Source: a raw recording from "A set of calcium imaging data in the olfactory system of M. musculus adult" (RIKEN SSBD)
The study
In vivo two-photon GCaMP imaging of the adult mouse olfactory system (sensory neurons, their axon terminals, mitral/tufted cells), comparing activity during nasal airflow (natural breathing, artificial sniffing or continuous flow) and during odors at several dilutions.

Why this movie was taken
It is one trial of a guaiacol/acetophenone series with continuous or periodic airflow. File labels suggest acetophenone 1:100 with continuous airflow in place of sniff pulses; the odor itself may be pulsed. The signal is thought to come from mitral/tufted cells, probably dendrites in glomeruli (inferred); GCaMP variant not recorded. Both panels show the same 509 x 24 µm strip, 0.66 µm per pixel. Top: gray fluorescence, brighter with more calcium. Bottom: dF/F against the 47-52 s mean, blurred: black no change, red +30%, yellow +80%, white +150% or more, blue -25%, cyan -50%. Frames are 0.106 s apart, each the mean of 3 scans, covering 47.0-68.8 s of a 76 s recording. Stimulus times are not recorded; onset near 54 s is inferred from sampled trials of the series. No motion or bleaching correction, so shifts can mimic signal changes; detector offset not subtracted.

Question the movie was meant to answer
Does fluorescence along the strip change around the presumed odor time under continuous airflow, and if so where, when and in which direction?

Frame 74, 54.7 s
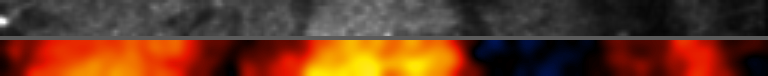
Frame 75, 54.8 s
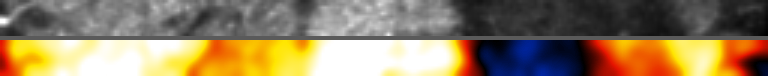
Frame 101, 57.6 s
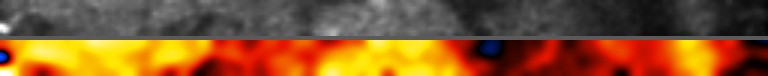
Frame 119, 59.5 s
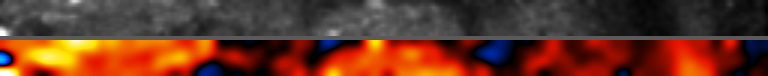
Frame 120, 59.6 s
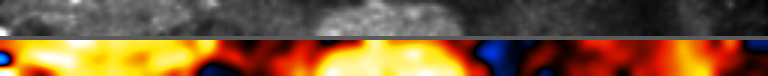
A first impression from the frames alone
The right-hand glomerulus mirrors its driven neighbours on two time scales: fast dips at each burst, and a slow elevation during their undershoot. Frames show the patch below baseline over its whole width at 54.8-55.0 s while neighbours near the display ceiling. Parts are weakly up between bursts from about 56.9 s. A +20-30% core appears at 60.9-61.3 s, just as the central, leftmost and left-of-centre patches sink below baseline, and it fades by about 64 s, about 1 s after they recover. The dips get shallower as the positive component grows, so the polarity drifts from suppression toward excitation within one train. Established: interglomerular inhibition exists, and loss of sensory input can also suppress output cells. Inference: a single push-pull coupling could explain both the fast opposition and the slow mirror. The rival is two separate processes, phasic suppression plus a slow excitation of the patch's own.

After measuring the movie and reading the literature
Odor-suppressed glomerulus stays active after the odor stops
One spot in the mouse olfactory bulb dims each time its neighbors light up to an odor pulse and stays brighter for a few seconds after the pulses stop, and in six recordings of one field an added slow signal predicts this better than a mirror image of either of two neighbors, although one neighbor's activity could still be its source.

In this strip most glomeruli brighten with every odor burst, but the right-hand patch does the opposite. At the first burst it drops by about a quarter while the centre rises more than twofold, and it dips at every later burst. After the train it stays 10-37% above baseline for a second or more. This holds in 6 of 6 movies, with either odor and either airflow, weakest in one guaiacol trial. All six are repeats of one field, probably one animal, with no odor-free control.

The pattern is not an obvious artefact. This movie drifts by 2.6 um, but the repeats barely move. Dips follow the patch's own brightness, and dark columns beside it brighten. Removing flanking glow keeps the post-train elevation but makes the mean late in the train negative in all six, so "excited between bursts" is not secure; only the upward drift is. Averaging three scans per frame blurs phase but cannot create a seconds-long elevation.

The first reader's description is right. The idea that one push-pull coupling explains both time scales is weakened but not excluded. Against it, a linear copy of the centre predicts only 4-7% elevation. Adding a slow term improves held-out prediction even over flexible opposite-sign copies of the centre or the left-of-centre patch, in all 24 comparisons. In both periodic trials the centre recovers to about 40% above baseline while the patch stays about 20% up, and under airflow alone the patch runs a quarter cycle from the centre.

For it, the left-of-centre patch is a better mirror than the centre. Its undershoot tracks the elevation across six trials (r = -0.94). At matched left-of-centre level the late-train rise is clear in only two of six movies at zero lag. With glow half removed, the best flexible copy beats the linear-plus-slow model in three of six. The early peak that I had counted as evidence shrinks to 0.3-0.8 s against this neighbour, and averaging may set it.

The best account remains phasic suppression plus a slow positive component, at about 70%. Whether that component is the glomerulus's own input, lingering odor, or slow rebound driven by neighbours cannot be told; a train-locked and a low-passed neighbour term fit equally well. Inhibition is itself inferred, since reduced sensory glutamate could give the same dips.

Suppressed, OFF and polarity-changing mitral/tufted glomeruli are reported in PMC8474650. What is left as new is their combination here, burst by burst. The probable source paper was not open to check. Imaging glutamate input in this glomerulus would decide most of this.

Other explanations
1. Single static opposite-sign coupling (the first reader's preferred reading): about 20%, chiefly if the partner is left-of-centre or an unseen glomerulus. For: opposite signs in bursts and just after, undershoot-elevation correlation -0.94, no matched-level drift in four trials. Against: gain mismatch, slow term helps in 24 of 24 comparisons.
2. One adapting coupling, neighbours inhibiting quickly and driving a slow rebound: about 35%. For: low-passed centre as the slow term fits as well as a train-locked term (cross R2 0.56 vs 0.53), plus the correlation in a check. Against: nothing measured separates it from rival 3.
3. The patch's own slow sensory drive, including low-level odor lingering: about 35%. For: facilitating glutamate input is published (PMC8059884); own airflow phase. Against: the tight link to left-of-centre undershoot; no input imaged.
4. Fast dips inherited from reduced sensory input rather than lateral inhibition: untested here. PMC8059884 found suppressed calcium mostly matched by glutamate decreases.
5. Drift, droop, neighbour glow, or processing: about 5%. Frames average 3 scans and the strip is one optical section, so phase within a burst is blurred but a seconds-long elevation is not created. Glow does distort the mid-train level.

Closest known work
Nearest opened: PMC8474650 (passages). Two-photon mitral/tufted glomeruli in mouse; of 500 output measurements, 28 ON+OFF, 2 OFF, 2 OFF rise followed by suppression, 9 suppressed, 18 with polarity change from rise to suppression over repeats. Same: suppressed and post-odor-active glomeruli next to excited ones. Left as new: burst-locked dips at 0.6 s with post-train elevation in one glomerulus, drift in the opposite direction, and a test against neighbours' undershoot.
PMC8059884 (passages): glutamate and calcium in mitral/tufted glomeruli show facilitating, biphasic and suppressive patterns across inhalations. Same: mixed components. Differs: I read no suppressed glomerulus with post-odor overshoot.
PMC3578271 (passages): OFF and inhibited responses in juxtaglomerular cells. Differs: other cells, slow pulses.
PMC6597857 (passages): inhalation-locked suppression of mitral and tufted cells. Differs: no post-train elevation in the passages read.
PMC11908152 (passages): suppression grows with excitation, acetophenone included. Differs: scored on a 1.2 s window; no post-odor dynamics in the passages read.
PMC6397952 (passages): cells selective for concentration increments or decrements. Differs: spikes, sniff-to-sniff steps.
PMC3610170 (passages): mitral/tufted glomerular imaging, anesthetized and awake; nothing matching in the passages read.
PMC4633092: not in the open collection.

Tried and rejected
Motion and detector droop; glow as the source of the post-train elevation. Linear, rectified and three-neighbour copies fit poorly on raw traces (mean cross R2 0.15-0.21); flexible monotone copies do better, up to 0.55 raw and 0.77 with glow half removed.
Withdrawn from my earlier draft: the earlier peak as evidence. The patch peaks 6.1-6.2 s after onset against 7.0-7.2 s for the centre trough, but only 0.3-0.8 s before the left-of-centre trough, and the last rebound inside a 0.6 s average can set that peak. Also narrowed: "swing does not shrink" holds in 5 of 6, and the dissociation from the centre in the periodic trials is 2 of 6 movies.
Not separated: the patch's own drive versus slow rebound. Lag and neighbour were picked for best held-out score in a check and lag; the 3 s constant came from a coarse grid using all trials. A monotone copy of the leftmost or far-right patch plus slow term was not run.

